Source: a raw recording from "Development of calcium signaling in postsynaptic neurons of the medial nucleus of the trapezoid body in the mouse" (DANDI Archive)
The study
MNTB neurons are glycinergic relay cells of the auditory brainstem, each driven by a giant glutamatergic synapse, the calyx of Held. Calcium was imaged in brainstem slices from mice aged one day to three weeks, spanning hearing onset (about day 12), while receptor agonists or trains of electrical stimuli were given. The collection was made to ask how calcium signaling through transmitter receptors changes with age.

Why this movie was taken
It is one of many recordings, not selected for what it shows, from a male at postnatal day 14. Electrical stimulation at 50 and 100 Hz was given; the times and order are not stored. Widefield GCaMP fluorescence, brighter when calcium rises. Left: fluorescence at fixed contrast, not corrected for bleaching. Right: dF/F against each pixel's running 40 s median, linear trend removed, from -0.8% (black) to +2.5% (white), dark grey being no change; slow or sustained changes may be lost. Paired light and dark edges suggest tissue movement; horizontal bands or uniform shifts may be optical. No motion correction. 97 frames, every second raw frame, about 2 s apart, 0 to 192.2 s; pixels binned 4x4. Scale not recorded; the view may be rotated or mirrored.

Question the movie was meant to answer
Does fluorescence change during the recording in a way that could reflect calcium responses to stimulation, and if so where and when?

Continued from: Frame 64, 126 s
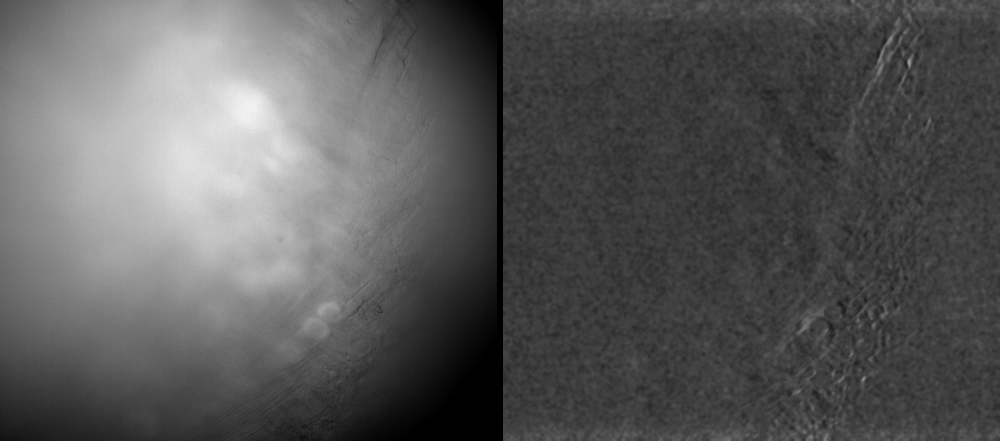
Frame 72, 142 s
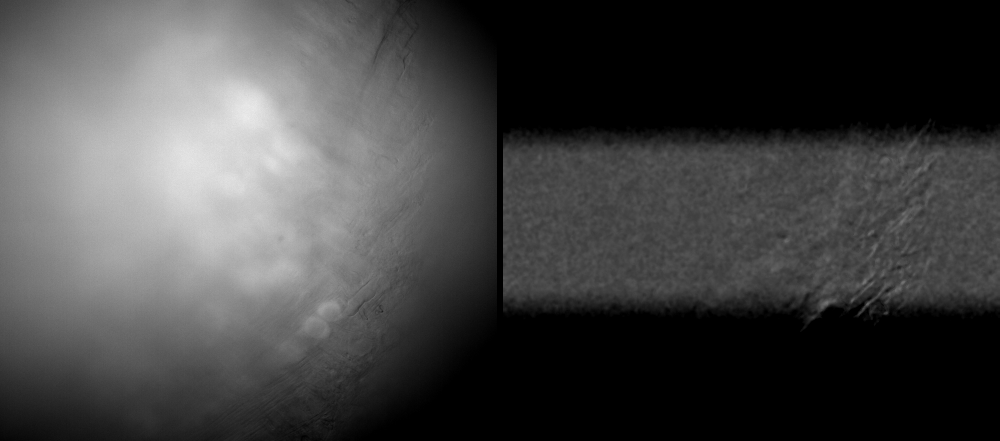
The MNTB neurons show no calcium rise that fills a soma in this interval. The faint darkening in the row below the uppermost spot deepens slightly at 128 s and is gone by 132 s, together with most of the paired fibre edges; a band at 130 s hides the tissue above and below the strip. Calcium returning from a small dip is possible, but the shared timing strengthens the movement or defocus reading. The labelled tissue then stays nearly flat from 132 to 136 s; these frames probably lie close to the running median, so a small response could be absorbed.

By 140 s the slice has shifted again: the whole fibre bundle regains paired edges, and the lowest pair gains a light flank bordered by dark. A diffuse light patch beside the upper fibres appears at the same time, so displaced tissue is likelier there than responding cells.

At 142 s the bands return across cells and surround. The row below the uppermost spot remains testable and silent, but the uppermost spot is clipped and the lowest pair largely hidden.

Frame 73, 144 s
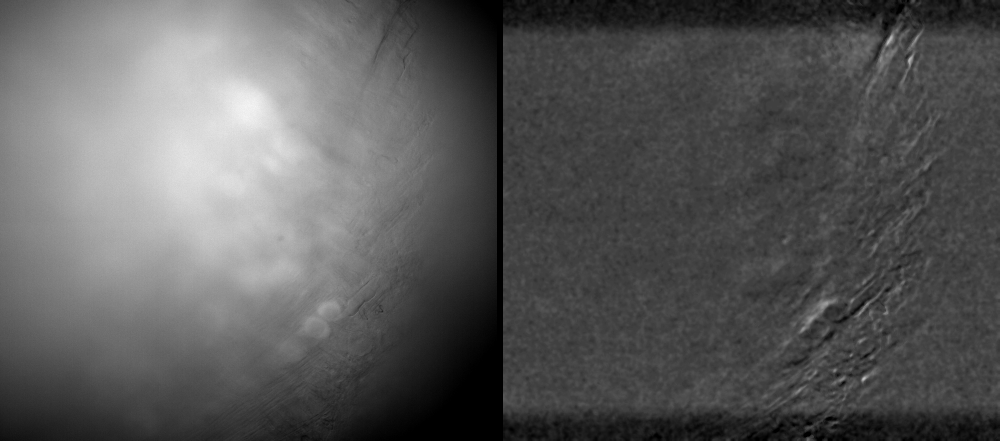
The MNTB neurons still show no calcium rise that fills a soma, and nearly all of them can be tested again. The tissue hidden at 142 s returns to near baseline within 2 s, labelled cells and unlabelled surround alike, so this is optical recovery rather than cells loading calcium. The uppermost spot, clipped at 142 s, does not stand out, and the row below it is flat or very slightly dark, so no sizeable response is under way in either. A faint light patch above the lowest pair was already present at 142 s and has not grown; a small sustained elevation there is possible, but unproven.

The lowest pair keeps the light flank and adjoining dark edge seen at 140 s, and paired edges run along the whole fibre bundle, as does the diffuse patch beside its upper end. The slice therefore probably remains displaced, which explains these features better than activity in somata or axons.

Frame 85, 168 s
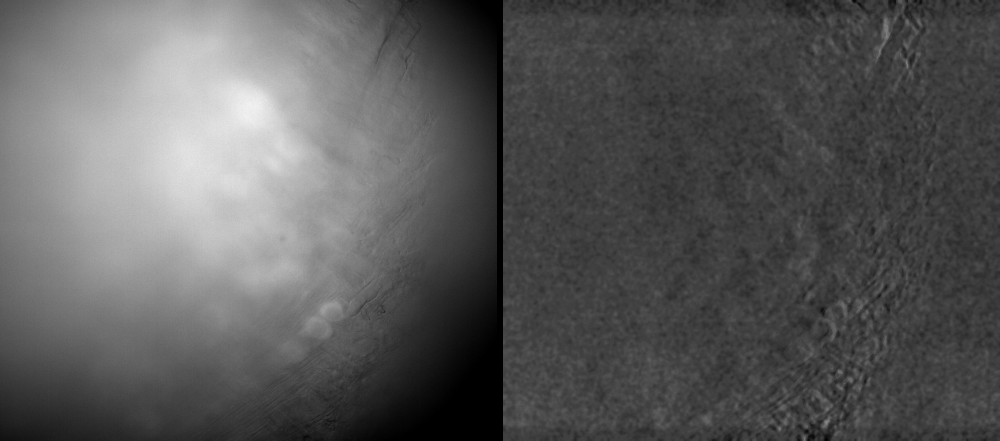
The MNTB neurons show local brightening late in this interval, but a change in slice depth or position explains it better than calcium entry. The cells lose their displaced edges by 148 s, near the running median, and stay almost featureless through 152 s. A slight diffuse rise at 156 s includes unlabelled surround. By 160 s a light oblique streak lies on the fibre-facing side of the uppermost spot, with mottled patches along the soma row. These persist at 164 s and weaken by 168 s.

A train that loaded several principal cells could produce a rise and partial decay, but calcium should fill somata. Instead the streak adjoins darker tissue, the lowest pair shows curved rims, and the fibre texture changes from parallel edges to a crossed, ring-like pattern. The slice moves toward the fibres by about a tenth of a soma's width between 144 and 160 s, and probably refocuses as well.

The soma that filled at 92 to 96 s stays within about 0.1% of its surroundings throughout, and the labelled tissue gains almost nothing over the surround, so a slice shift of this size does not reproduce that event. The dark bands from 158 to 164 s are optical.

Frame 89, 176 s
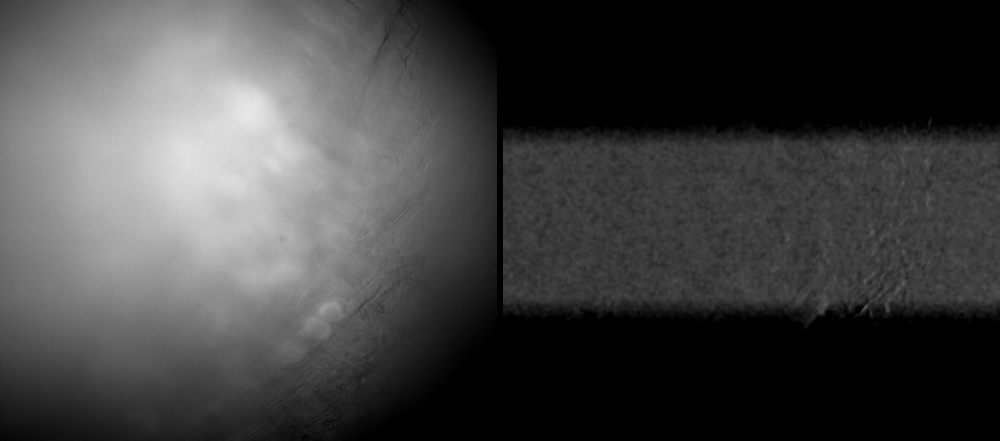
The MNTB neurons show no secure calcium rise, and the brightening from 160 s fades as the slice settles. The oblique streak beside the uppermost spot and the soma-row patches are weaker at 170 s and gone by 172 s, just as the crossed fibre texture flattens. Pumps and exchangers could clear a calcium load over these seconds, but the shared timing again favours movement or refocusing, and the flatness at 172 s may partly reflect closeness to the running median.

At 174 s a small light patch appears on the lowest pair and persists at 176 s, interrupting the strip's lower edge. Calcium entry into one of these cells is possible. However, dark edges adjoin it at 174 s, paired fibre edges return, and the same pair gained light flanks when the slice shifted at 122 and 140 s, so displacement is likelier.

The dimming at 174 s and the bands at 176 s include unlabelled surround and are optical. The row below the uppermost spot stays silent; the uppermost spot is clipped and untested.

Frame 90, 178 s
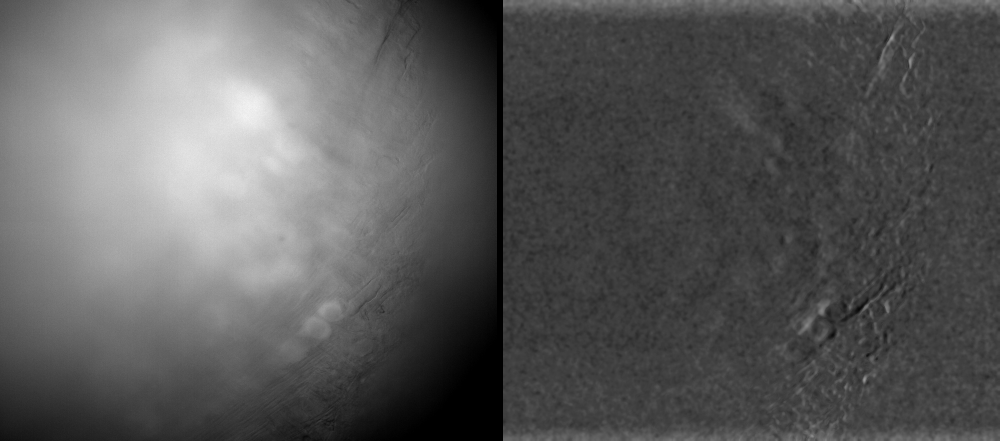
The MNTB neurons still show no calcium rise that fills a soma, and the lowest pair can now be read in full. The light patch that seemed to sit on these cells at 174 and 176 s resolves into flanks on the side away from the fibres, with dark rims on the fibre-facing side and interiors close to baseline. Calcium entry should brighten the cell body, so this supports displacement, probably a small slice shift away from the fibres.

The uppermost spot, clipped at 176 s, carries a faint oblique streak, also on its flank away from the fibres, with a weak mark among the cells below. A small response there is possible, but the shared direction and the paired edges along the whole fibre bundle favour the same movement.

The hidden regions return to near baseline within 2 s, labelled tissue and unlabelled surround alike, so this is optical recovery rather than cells loading calcium.

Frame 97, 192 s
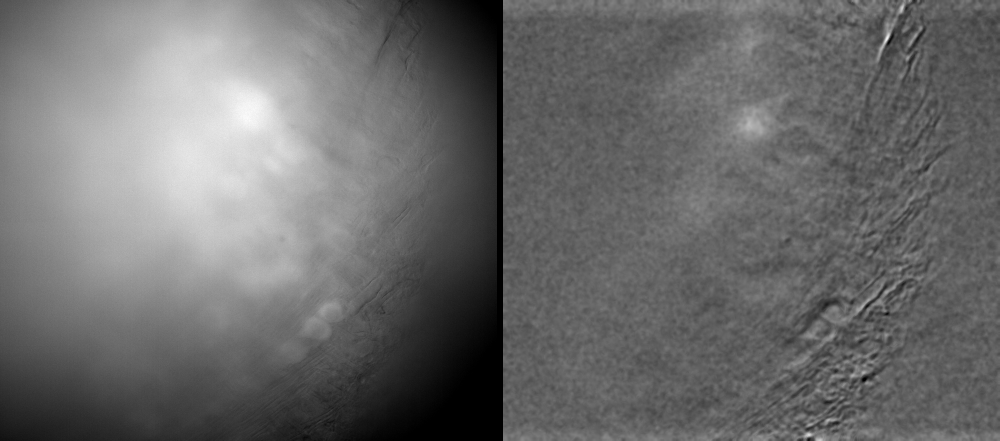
The uppermost soma-like site gives a second candidate for calcium entry, but slice movement remains at least as likely. From 180 to 186 s it carries a compact, slightly oblique patch about 0.3% above nearby tissue. From 188 s the patch becomes rounder and stronger, reaching about 0.7% by 192 s, centred on the part of the spot nearest the row below.

The rounded shape without a strong opposing dark edge would suit a loaded soma, perhaps one driven repeatedly through its calyx. Yet the build-up over more than 10 s is slow for one brief train. After 186 s the slice also reverses and shifts back toward the fibres, faster than during the 92 to 96 s event; the fibre texture becomes crossed at 190 s and sharpens by 192 s, suggesting refocusing that could concentrate light from this bright site. The lowest pair shows rims without clear filling. The broad rise is only about 0.2% stronger in labelled tissue than in the surround, so much of it is probably optical.

The recording ends before any decay. The 92 to 96 s event, with its filled soma and decaying tissue glow, therefore remains the better candidate.

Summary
MNTB principal neurons are normally driven by one calyx of Held each. Spikes and glutamate receptors can admit calcium, and buffers, pumps and exchangers then clear it. Here, most GCaMP-labelled somata stayed near their running baseline for 192 s.

The best candidate response came at 92 to 96 s. A soma above the lowest pair brightened as a filled patch, about 0.8% above its surroundings at 94 s. Other sites in and near the soma row peaked at 96 s, and all matched their surroundings by 98 s. The labelled tissue as a whole rose about 0.65% above the surround at 96 s, then decayed smoothly until about 110 s.

A weaker diffuse rise at 36 s, about 0.4%, faded by 42 s but began with a slice shift. The uppermost site built up slowly from about 180 s, reaching 0.7% at 192 s, when recording ended.

The slice moved repeatedly, shown by paired fibre edges and soma rims. Field-wide bands and steps, as at 16, 22 and 142 s, included unlabelled surround and were optical.

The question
Yes, probably once. At 92 to 96 s fluorescence rose in the soma above the lowest pair, in a few other labelled sites and diffusely across the labelled MNTB, with the fast rise and slower decay of a calcium indicator. Larger slice shifts, as at 36, 44 and 158 s, did not make this soma fill, and field-wide optical steps lacked the contrast between labelled tissue and surround. Two other recordings, over the same stretch of acquisition, also change abruptly between about 92 and 98 s, one with brightening tissue and the other with a slice jerk, so a timed stimulus is likely. The stimulus times are not stored, so neither the link nor the frequency, 50 or 100 Hz, can be proved.

The rises at 36 s and in the uppermost site at 180 to 192 s are less secure, because movement or refocusing accompanied both. Clipped bands, 2 s sampling and the running median could hide small, brief or sustained responses, so silence elsewhere is not shown.

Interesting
1. Labelled sites peaked at different times between 92 and 96 s, and the diffuse glow outlasted the somatic patches. If this was calcium, calyces may have been recruited unevenly, or cells and neuropil may differ in entry and clearance. Confidence is moderate for the response and low for the order. Motion-corrected full-rate traces aligned to stimulus times, repeated with glutamate receptor blockers, would test it.

2. The uppermost site brightened over more than 10 s, slower than expected from one brief train, yet did not stand out at 92 to 96 s. Repeated trains or metabotropic receptor signalling with store release are possible, but so is refocusing. Confidence is low. A longer recording with a calcium-insensitive second fluorophore, then mGluR blockers or store depletion, would separate these.

3. The lowest pair changed from blurred spots at 0 s to well-outlined round cells by 84 s, with a third round cell dimly visible beside them at 142 and 192 s, while the spots above them lost contrast. I am fairly sure of the change. It is probably focal or slice drift, with bleaching adding to the lost contrast, though swelling of stressed cells is possible. Image stacks with a volume marker, plus a viability dye, would distinguish them.

